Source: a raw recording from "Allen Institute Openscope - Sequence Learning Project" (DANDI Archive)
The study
Head-fixed mice on a running wheel passively watch three 2 s greyscale natural movie clips (A, B, C) while a multi-plane two-photon microscope images four visual cortical areas at two depths each. Random-order sessions come before and after training sessions in which A-B-C repeats for 50 min. The project asks whether cortical neurons come to predict a learned sequence, and whether this is common to several areas.

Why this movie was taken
It is one routine excerpt of many, not chosen for its content. It is a training session (1 earlier one on record), repeats 177-187 of 500, 18 min in. Awake male mouse 680787, 101 days old, Cux2-CreERT2;Camk2a-tTA;Ai93; primary visual cortex, 165 µm deep. GCaMP6f in upper-layer excitatory neurons brightens when a cell fires. Left: fluorescence, fixed contrast. Right: same field as dF/F against each pixel's median in the clip, black 0% to white +25%; flickering speckle is noise. 142 frames over 59.26 s, about 0.42 s each (4 raw frames averaged), so fast events are blurred; smoothed, motion-corrected by the authors. Pixels 1.19 µm. Clips run back to back: A at -1.3 s, B 0.7, C 2.7, A 4.7, and so on, each recurring about every 6 s. Recorded running speed is 0 throughout.

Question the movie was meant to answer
Which cells, if any, change brightness, when, and is there any relation to the clip shown?

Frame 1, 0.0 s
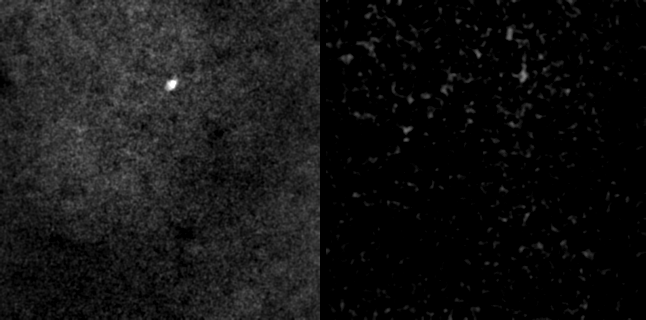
These are upper-layer excitatory neurons of primary visual cortex, 165 µm down, in layer 2/3. They receive visual drive relayed from thalamus largely through layer 4, along with local recurrent and feedback input, and local inhibition normally keeps their firing sparse. When one spikes, calcium enters through voltage-gated channels and binds GCaMP6f, which brightens within tens to hundreds of milliseconds and decays over several hundred more, so a short burst should span only one to a few of these averaged frames. The A-B-C sequence repeats unbroken, which lets us ask whether any cell fires at the same phase of each 6 s cycle; such locking would show a link to the clip, but could not alone separate visual tuning from learned prediction.

Now, 1.3 s into clip A in a stationary mouse, the population looks quiet. Diffuse fluorescence, probably mostly neuropil, fills the field with few resolvable somata, and the small dark gaps are probably vessels. One compact soma is far brighter than everything else, yet has no matching dF/F rise, so it sits near its own median. In an excerpt of this same field recorded five days earlier, this body brightened together with several branching dendrites, so it is a neuron, probably with high resting calcium or heavy indicator expression. The scattered dF/F flecks lack convincing cell shapes and are best read as noise.

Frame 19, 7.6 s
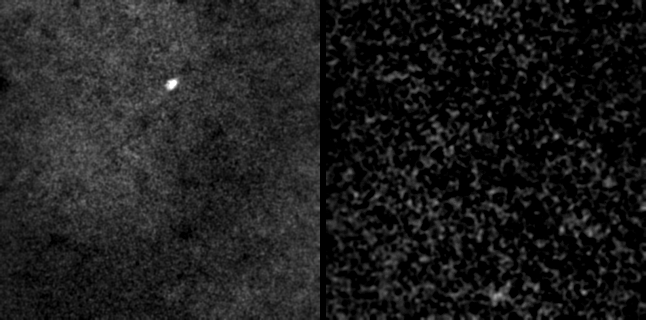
Different neurons now fire briefly, one at a time, as expected of sparse layer 2/3 activity. One soma-sized spot brightens at 3.8 s, about 1.1 s into clip C, and is gone 0.4 s later. A stronger neuron elsewhere rises at 5.0 s, 0.3 s into A, peaks about 22% above its median at 5.5 s and is back to baseline by 6.3 s, fitting a short burst followed by GCaMP6f decay. Because it is still rising 0.8 s into A, the first frames of A are its likelier visual drive, although calcium lag leaves the end of C open.

A patch at the field's upper margin at 6.3 s, 1.6 s into A, may be another cell. At 6.7 s, just as B begins, a neuron near a side margin flares by about 20% and fades by 7.6 s, so its spikes probably came at the end of A. A patch near the lower margin at 7.6 s is less certain.

By 7.6 s, 0.9 s into B, low dF/F is widespread, perhaps shared neuropil input or a brightness shift. The persistently bright neuron shows no transient. Each event has been seen once, so clip locking remains untested.

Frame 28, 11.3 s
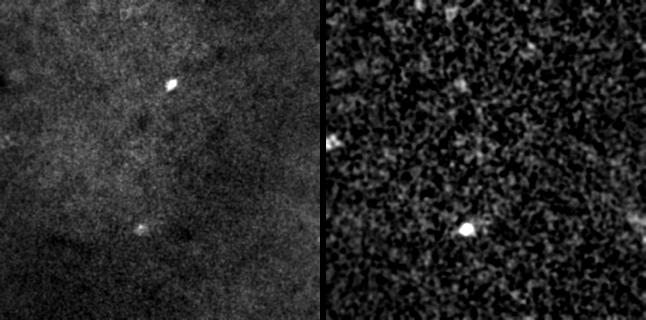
Sparse firing continues, with neurons taking turns, and one returns at the phase where it fired before. A neuron near one side margin fires late in clip B, bright at 8.4 and 8.8 s and nearly cleared by 9.2 s, as the cell that flared at 6.7 s brightens faintly across the field. A second strong responder, cut by the margin, appears at 8.8 s, 0.1 s into C, so its spikes may belong to the end of B; it fades by 9.7 s and brightens again, more weakly, at 11.3 s, so it is not confined to one clip. At 9.2 s, 0.5 s into C, another neuron at the field's edge fires strongly and decays over the next frame.

Other cells follow singly: one at 10.1 s in mid-C, one near the upper margin at 10.5 s, one at 10.9 s just into A. At 11.3 s, 0.6 s into A, a soma leaps to about 37% above its median. It sits exactly where the neuron of 5.0-5.5 s fired early in the previous A, so this is the same cell, and a first sign of clip-locked drive.

Background dF/F falls by 8.8 s and rises again by 11.3 s; neuropil, screen light and focus are all possible. Two cycles cannot yet prove locking.

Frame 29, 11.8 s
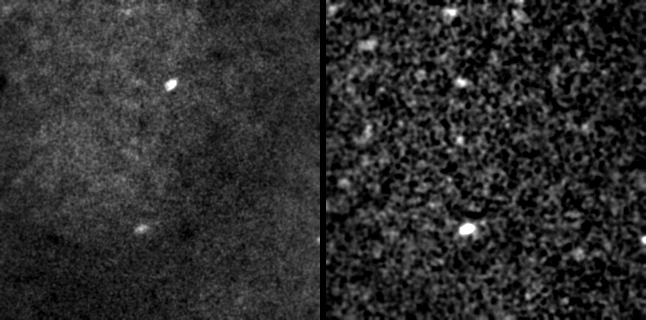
The early-A neuron stays active, 1.1 s into clip A: its soma rises slightly further, from about 37% to 40% above its median, so its calcium has stayed high across two averaged frames. GCaMP6f alone would have dimmed by now, so it probably kept spiking for part of this interval. The burst also outlasts its previous one, which began at 5.0 s and was fading by 5.9 s, so the phase is repeated but the strength is not.

A weaker neuron beside the persistently bright one, already raised at 11.3 s, is brighter now, a second begins to rise, and a spot at the upper margin persists, so a few cells overlap in time. The cell cut by one side margin has dropped to background, while a small spot at the opposite margin grows brighter and appears in raw fluorescence. Other small spots, seen once, remain uncertain.

The persistently bright neuron is unchanged. If the early-A neuron is locked to A, it should brighten again near 17.3-17.8 s.

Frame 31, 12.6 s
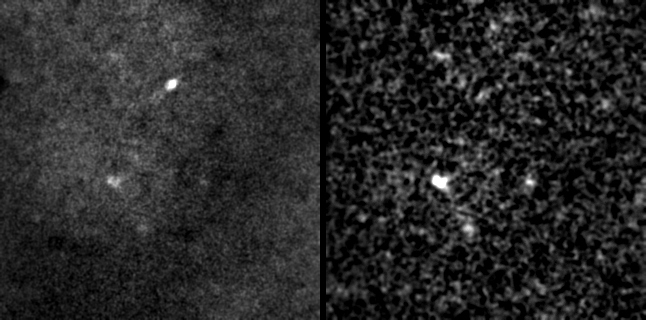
Activity passes quickly to new neurons as clip A ends, so firing stays sparse, though several cells briefly coincide. At 12.2 s, 1.5 s into A, two neurons brighten strongly: one was faintly raised at 11.8 s, the other not. The first is nearly gone by 12.6 s and the second leaves a faint remnant, as expected of short bursts followed by calcium clearance. The weaker neuron noted earlier is at its brightest at 12.2 s, then falls.

The early-A neuron has dropped to a third of its peak by 12.2 s and stays there at 12.6 s, so its intense firing had probably ended by about 11.8 s, with a little continuing. Another neuron, appearing at 12.2 s, remains visible at 12.6 s. A further strong onset at 12.6 s comes just before B, so late A is its likelier visual drive, if any.

A faint process seems to extend from the persistently bright body, fitting a dendrite of that neuron; its change between frames is small. For the cells that have only now fired, locking remains untested.

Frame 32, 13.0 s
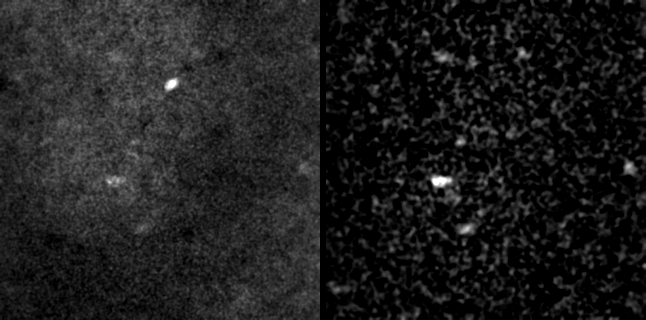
The late-A responder stays calcium-loaded into clip B: its soma is still at or near the dF/F ceiling 0.3 s after the switch, but is dimmer in raw fluorescence than at 12.6 s, down from about 37% to 25%. Its spiking has therefore probably eased, with GCaMP6f decay carrying the signal across the clip boundary, so this persistence is not evidence of a response to B. The weak spot beside it is the early-A neuron, holding a steady remnant, while a third cell has returned to background. Near one side margin a cell brightens in both raw fluorescence and dF/F; it is the one that flared at 6.7 s, also just after an A-to-B switch, so firing at the end of A is plausible on two cycles. A small mid-field spot is less certain.

Diffuse dF/F falls across the field, so shared neuropil activity or screen light may have dropped. The fixed pattern of vessels and dim somata stays as sharp as before, so a large focus shift is unlikely, although a slight one cannot be excluded.

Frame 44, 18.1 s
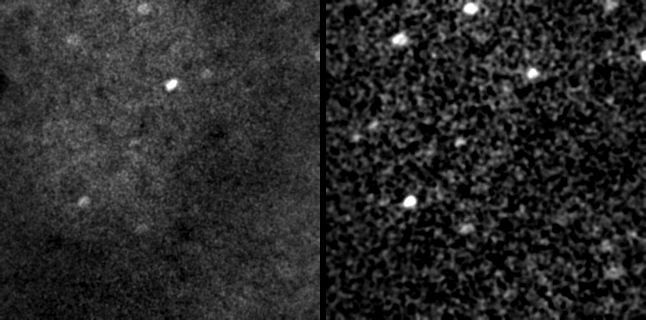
The early-A neuron fires again in the third A cycle, as its phase predicted. Before it, the late-A responder and its companions had cleared by 13.9 s. At 14.3 s, 1.5 s into B, two other neurons, one cut by the side margin, flare by about 25% and are almost gone 0.4 s later. The late-B neuron of 8.4 s stays silent this time. One cell fires at 16.0 s in mid-C, in the place and near the phase of the 10.1 s event.

The early-A neuron then starts at 17.2 s and peaks at 17.7 s, 0.9 s into A, at about 34%. Three successive A clips have now recruited it at 0.3-1.1 s, which is good evidence for locking, whether through visual tuning or learned timing.

By 18.1 s, 1.4 s into A, it has faded and five other soma-sized spots, one cut by the side margin, stand out, most having risen within 0.4 s. Several cells also coincided near this phase one cycle earlier, at 12.2 s, so shared visual drive is plausible. Diffuse dF/F is low in C and high in mid-A, suggesting common input, screen light or a focus shift.

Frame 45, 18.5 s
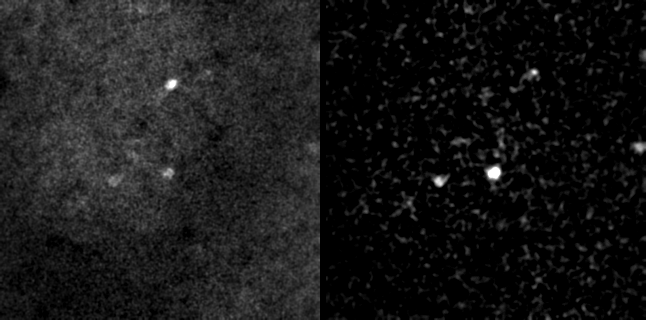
Active neurons turn over almost completely as clip A ends. By 18.5 s, 1.8 s into A, two of the five strong cells have nearly vanished, a third is barely above background, and the margin cell and the one near the persistently bright neuron are weaker. Meanwhile two mid-field somata, absent 0.4 s earlier, rise in both raw fluorescence and dF/F, one to the display ceiling. The weaker of the two, about 20% above its median, sits exactly where the late-A responder fired at 12.6 s and at the same phase, so that neuron has now answered two successive A endings. The stronger one is a different cell a little way off.

The ended bursts fall to about a quarter in 0.4 s. That is within reach of GCaMP6f, whose half-decay in mouse visual cortex averages 0.14-0.35 s [PMC4177405], so no focus shift is needed, and the fixed pattern of vessels and dim somata is as sharp as before. The diffuse dF/F also drops, which neuropil or screen light could explain. A faint process again seems to leave the bright neuron, fitting a dendrite.

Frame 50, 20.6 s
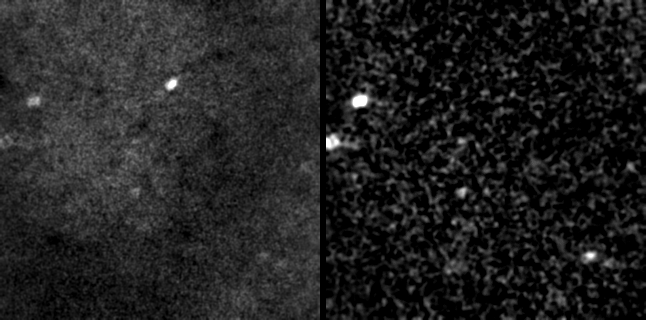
The late-A neuron peaks across the A-to-B switch, then the field goes nearly quiet before the late-B neuron returns. From 18.5 to 18.9 s the stronger mid-field cell dims while the late-A neuron climbs from about 20% to 57%. These opposite changes fit separate spike bursts, not a uniform focus shift. Both then fade over one or two frames, as expected of GCaMP6f clearance. The early-A neuron, silent at 18.5 s, fires a second burst at 18.9 s, 0.1 s into B, and fades by 20.6 s, so it is not strictly confined to the start of A.

At 20.2 s a neuron near the lower margin fires. At 20.6 s, 1.8 s into B, it is almost gone, a nearby cell is bright, and two neurons on the opposite side jump up together: the side-margin soma and the cell cut by the margin. Both occupy the places of the pair that fired at 8.4-8.8 s, also late in B. They skipped the intervening cycle, when other cells fired at 14.3 s, so drive late in B appears to be phase-specific but to fail on some repeats.

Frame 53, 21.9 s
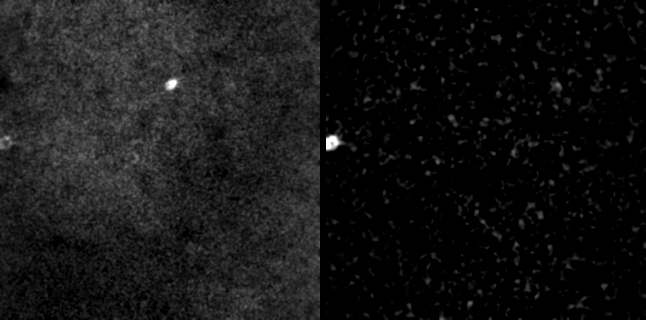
The late-B pair parts company as B gives way to C: one neuron stops while its margin neighbour keeps firing. The late-B soma fades to a weak trace at 21.0 s and to background by 21.4 s, fitting a brief burst followed by calcium clearance, while the cell near the lower margin is already gone by 21.0 s.

The margin cell peaks at 21.0 s, drops sharply at 21.4 s, then returns by 21.9 s, 1.2 s into C. Its bright rim and darker centre, also visible in raw fluorescence, fit cytosolic GCaMP6f excluded from the nucleus, so this is a convincing neuron. A second burst is the likeliest reading, since the field barely moves sideways.

At 21.4 s, 0.6 s into C, a neuron at the opposite edge fires briefly. A cell in the same place fired at 9.2 s, 0.5 s into C, so a response soon after C begins is possible on these two cycles.

Diffuse dF/F falls through C, as in the previous cycle, so clip-linked neuropil input gains some support; screen-light changes remain possible.

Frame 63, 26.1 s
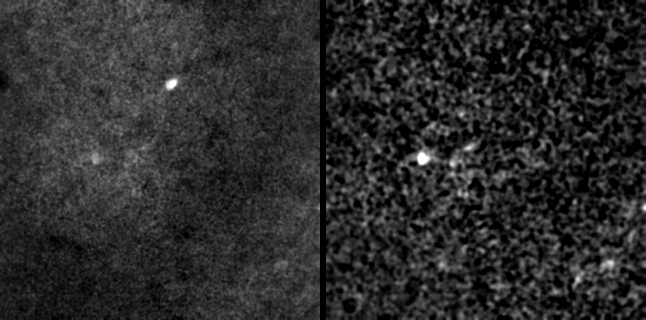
Clip A recruits the early-A neuron for a fourth successive cycle, after sparse firing at the end of C. The margin neuron is silent by 22.7 s, when another soma reaches the dF/F ceiling just as A begins, so its spikes probably came late in C; it mostly clears within 0.4 s. At 23.5 s, 0.7 s into A, the early-A neuron reaches about 31%, together with two others, one near the persistently bright neuron and one near the upper margin. All three fade by 24.0 s, 1.2 s into A, when weaker somata take over, two of them in the places of cells that fired at 18.1 s at nearly the same phase. Individual cells, not only the population, therefore tend to repeat in A.

The late-A neuron fails this time, and early B is nearly silent. At 26.1 s, 1.3 s into B, one soma fires strongly, with a weaker streak nearby that may be a process or a second cell. In the lower corner, one cell shows at 22.3-22.7 and 26.1 s and a neighbour at 24.0 s.

Diffuse dF/F rises in mid-A, drops near the A-to-B switch and rises late in B, fitting shared neuropil input or screen light.

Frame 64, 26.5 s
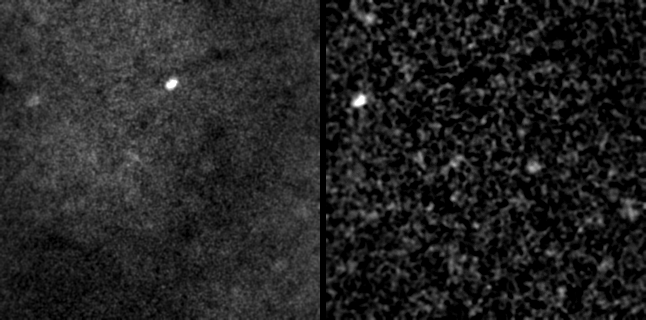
The late-B neuron fires again as B nears its end. The soma that was at the dF/F ceiling at 26.1 s is back near background 0.4 s later. Near the side margin another soma, silent just before, rises to about 23% at 26.5 s, 1.7 s into B, and is also visible in raw fluorescence. It lies within about 1 µm of the neuron that fired at 8.4 and 20.6 s, so the same cell has now answered three of the last four B clips, at 1.7-1.8 s each time. That is single-cell locking with an occasional failure, and the late frames of B are its likeliest visual drive; firing in anticipation of C would have the same timing.

The first cell's loss is compatible with fast GCaMP6f clearance. The nearby oblique streak fades too, leaving a faint patch, so shared dendritic signal remains possible. A weaker mid-field cell emerges, and the lower-corner neuron dims.

Late-B drive therefore includes at least one reliable cell among others that change from cycle to cycle.

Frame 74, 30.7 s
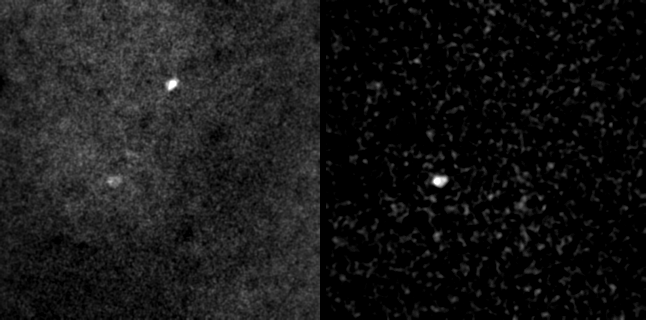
Neurons repeat their earlier phases one by one from C through A. The late-B soma and the ring-like margin cell are both bright at 26.9 s, as at 8.8 and 20.6 s, and clear by 27.3 s. At 28.2 s, 1.4 s into C, a lower-corner cell fires where cells fired at 10.1 and 16.0 s, at 1.2-1.4 s into C. At 28.6 s, just before A, another soma fires strongly; it matches the neuron of 22.7 s in place and phase, so late C probably drives it.

The early-A neuron is silent in this cycle, its first failure since 5.0 s. At 29.4 s, 0.6 s into A, a different cell near the lower corner reaches the dF/F ceiling, then decays through 29.8 s. At 30.3 s, 1.5 s into A, a cell at the upper margin fires at about the place and phase of the 6.3 s patch. At 30.7 s, just as B begins, the late-A neuron is intensely bright in raw fluorescence too, its third burst at this phase after 12.6 and 18.5 s and one failure.

Diffuse dF/F is high early in A and falls to a low at the switch to B, as in the previous cycle.

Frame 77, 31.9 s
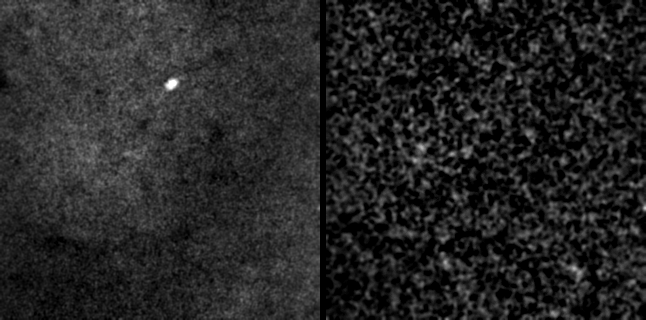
The late-A neuron stops firing and clears its calcium, leaving the sampled population nearly silent through mid-B. Its soma is still bright at 31.1 s, but smaller and dimmer, and merges into background by 31.5 s, fitting GCaMP6f decay after a burst that ended around the A-to-B switch. No strong new soma follows B onset, matching the quiet early B of the previous cycle.

Diffuse dF/F is lowest at 31.1 s, 0.4 s into B, then rises across the field through 31.9 s. The soma vanishes while this background is rising, so a general dimming cannot explain its loss. The dip at B onset and later recovery resemble the previous cycle, modestly favouring clip-linked neuropil input, though screen light or focus could follow a similar course.

A faint, broad patch near the former soma at 31.5 and 31.9 s may be a weakly active or out-of-focus cell. The lower-corner neuron may be returning at 31.9 s, and a small spot at the side margin is uncertain.

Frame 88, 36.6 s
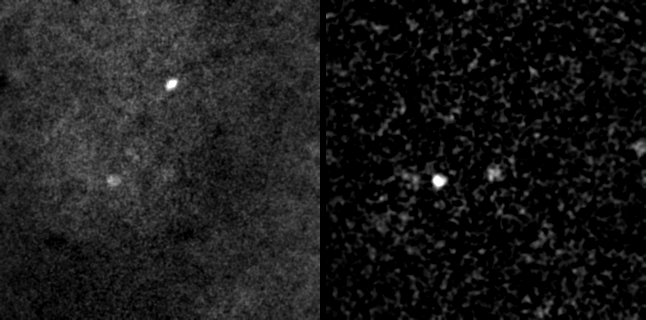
The clip sequence again recruits the same small set of neurons in turn. At 32.4 s, 1.6 s into B, a mid-field cell fires where a weaker one did at 26.5 s. At 32.8 s, as C begins, the late-B neuron fires, its fourth burst at this switch. At 33.2-33.6 s the edge neuron is bright 0.4-0.8 s into C, as at 9.2 and 21.4 s, and another cell fires nearer the upper part of that margin. At 34.5-34.9 s the late-C neuron of 22.7 and 28.6 s returns weakly with a lower-corner cell, and a strong new soma appears 0.1 s into A.

The early-A neuron responds only faintly, at 35.7 s. Two cells of the 18.1 s group return weakly at 36.1 s, 1.3 s into A. At 36.6 s, 1.8 s into A, the late-A neuron reaches about 31%, with a weaker companion that also accompanied it at 18.5 s. Its position matches the bursts of 12.6, 18.5 and 30.7 s, so one neuron is locked to the end of A.

Diffuse dF/F is already low here, just before B, so B onset cannot cause this dip; late-A neuropil decline, or screen light, is likelier.

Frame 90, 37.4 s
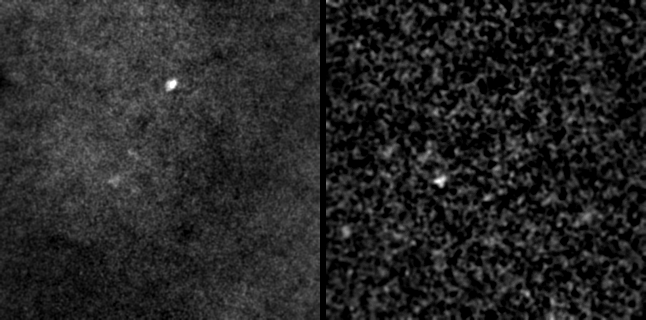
The late-A neuron holds its calcium high across the switch to B, then loses most of it, while its weaker companions stop first. Its soma is still at the dF/F ceiling at 37.0 s, 0.3 s into B, as a fuller disc that is also clear in raw fluorescence, so spiking probably continued close to the switch. By 37.4 s only a small, irregular remnant is left, as expected of GCaMP6f decay after a burst, though a slight focus shift could have sharpened the drop. The mid-field and side-margin companions are already gone by 37.0 s.

No strong new soma follows B onset, the third consecutive cycle with a quiet early B. That fits drive falling away after late A, but B could still recruit cells outside this field.

Diffuse dF/F rises through both frames while the soma fades, so general dimming cannot explain its loss. The recovery from a low near the A-to-B switch resembles the previous cycle; neuropil input, screen light and focus remain possible.

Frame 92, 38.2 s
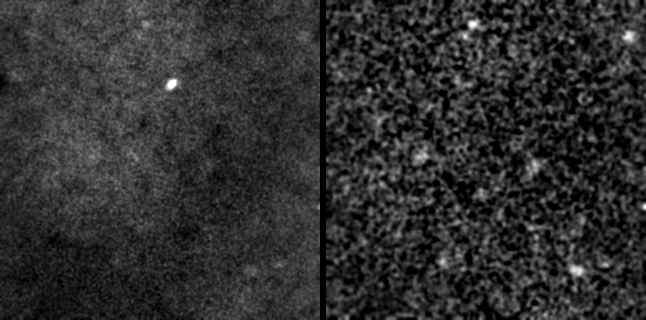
Several neurons become active together late in clip B, ending its quiet early phase. The late-A neuron's remnant has cleared by 37.8 s, 1.1 s into B, when a single soma toward one side, already faintly raised at 37.4 s, peaks moderately. By 38.2 s, 1.5 s into B, that soma has returned to background. Neurons near the upper margin, in the upper corner and toward the lower margin are now moderately bright, about 10-15% above their medians, with a cell cut by the side margin. Their onset within 0.4 s fits near-coincident bursts. One of two weaker mid-field patches sits where a cell fired at 26.5 and 32.4 s, both 1.6-1.7 s into B, so this neuron has now repeated its phase in three successive cycles.

Late-B firing thus recurs both across the population and in individual cells, supporting shared visual or recurrent drive at this phase. Diffuse dF/F rises too, so neuropil input may be increasing, or screen light changing; these somata brighten beyond their own surroundings and the earlier soma fades, so uniform brightening is not the whole explanation.

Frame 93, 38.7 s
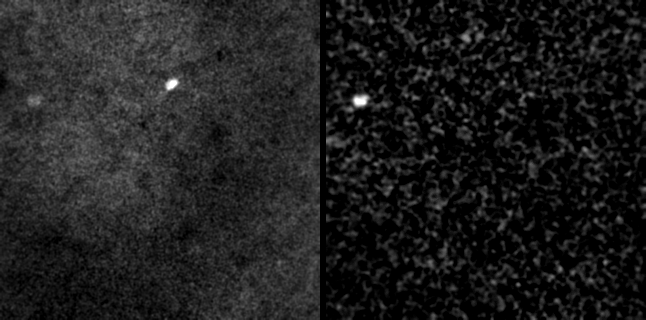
Activity collapses from a loose group to one strongly firing neuron just as clip B gives way to C. That neuron is the late-B cell: at background 0.4 s earlier, it rises to about 23% and is clear in raw fluorescence. Since calcium lags spiking and C is only beginning, its burst probably came in the last frames of B. The same soma fired at 8.4, 20.6, 26.5 and 32.8 s and missed only 14.3 s, so it has answered five of the last six B clips at 1.7-2.0 s. This is reliable locking for a single neuron, though tuning to the end of B and anticipation of C would look alike here.

The late-B group vanishes together, leaving faint traces, while diffuse dF/F falls sharply. Falls from 10-15% to a few percent in 0.4 s are compatible with GCaMP6f clearance after short bursts, and the fixed pattern of vessels and dim somata is as sharp as before, so a focus shift is not required. The late-B soma brightens against this decline, so general brightening cannot explain it.

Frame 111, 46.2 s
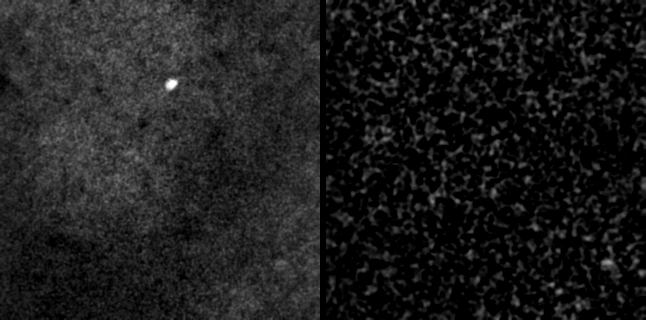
The locked neurons return one after another through this cycle, between quiet stretches. The late-B soma has cleared by 39.9 s, when a different neuron near the persistently bright one fires 1.1 s into C. At 41.6 s, 0.8 s into A, the early-A neuron fires strongly again, at about 31%, after a missed cycle and a weak one. At 42.0 s, 1.2 s into A, the upper-margin cell fires as it did at 30.3 s, and the bright neuron's neighbour of 18.1 s is weakly active. At 42.9 s, 0.1 s into B, the late-A neuron reaches about 57%, equal to its strongest burst at 18.9 s, and is mostly gone by 43.3 s. It was silent at 42.4 s, 1.7 s into A, so this burst starts slightly later than before.

A mid-field cell fires at 44.1 s. The late-B neuron answers weakly at 44.6 s, about 13%, and the ring-like margin cell, in the same place as at 21.0 s, is weak at 45.0 s. So timing repeats while strength varies widely. By 46.2 s a lower-corner neuron is weakly active.

Diffuse dF/F is lowest at 42.4 s, repeating the dip of 36.6 s, which fits neuropil decline late in A or screen light.

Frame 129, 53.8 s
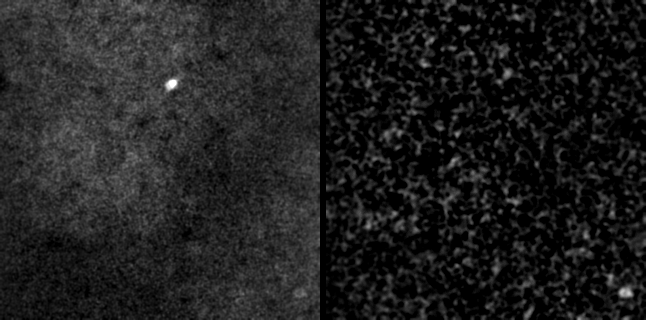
Sensory drive to the locked cells weakens here: some answer faintly and others fail. At 46.7 s, just before A, the late-C neuron returns weakly. A side-margin cell fires at 47.1 s, 0.3 s into A; it earlier fired at 6.7 s as B began, so it shows no fixed phase. Another soma rises at 47.5 s. At 48.3 s, 1.5 s into A, the upper-margin cell of 30.3 and 42.0 s fires again beside one other cell. The early-A and late-A neurons both stay silent through this A clip, and no soma is active at 48.8 s, 0.1 s into B, when diffuse dF/F is near its lowest, repeating the dip around the A-to-B switch.

The late-B neuron answers at 50.4 s, 1.6 s into B, with only about 15%. At 51.3 s, 0.5 s into C, the edge neuron fires in the same place as at 9.2, 21.4 and 33.6 s, always 0.4-0.9 s into C. It is not the ring-like margin cell, which stays quiet. By 52.5 s a lower-corner neuron is active beside an adjacent cell, with two mid-field somata. At 53.8 s, 1.0 s into A, a different neuron nearby has replaced them, so this corner holds several cells with differing phases; the early-A neuron fails again.

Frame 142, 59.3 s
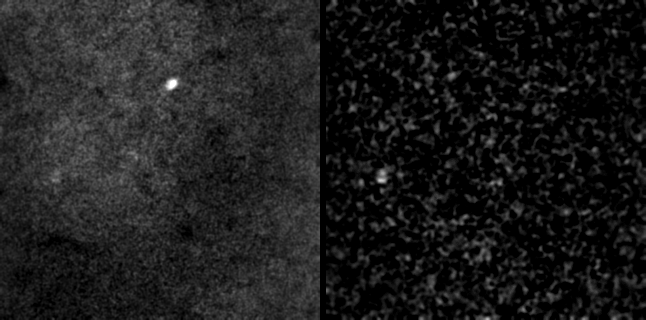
The population ends quietly, with isolated layer 2/3 neurons taking brief turns and the locked cells failing together. The corner neuron's calcium has cleared by 54.6 s. The late-A neuron stays silent around the A-to-B switch, few convincing cells remain through 55.5 s, and the late-B neuron is silent as well. At 56.3 s, 1.5 s into B, a soma near the opposite lower corner fires instead, and is gone by 57.2 s. Two weaker spots appear in C at 57.6 s. At 59.3 s, 0.5 s into A, another soma brightens in both raw fluorescence and dF/F, while the early-A neuron does not.

Failures in several cells at once could reflect lower arousal, adaptation or chance; the mouse stays still throughout, so running cannot account for them.

Diffuse dF/F dips before B and through C, and peaks late in B, as in several cycles, fitting neuropil input or screen light. The bright neuron's faint process varies without any clear relation to the clip.

Overall, several single neurons fired at fixed clip phases, although none on every repeat: the early-A and late-A neurons answered about half of the A clips, the late-B neuron most B clips. Whether this is visual tuning or learned timing cannot be told from a fixed order.

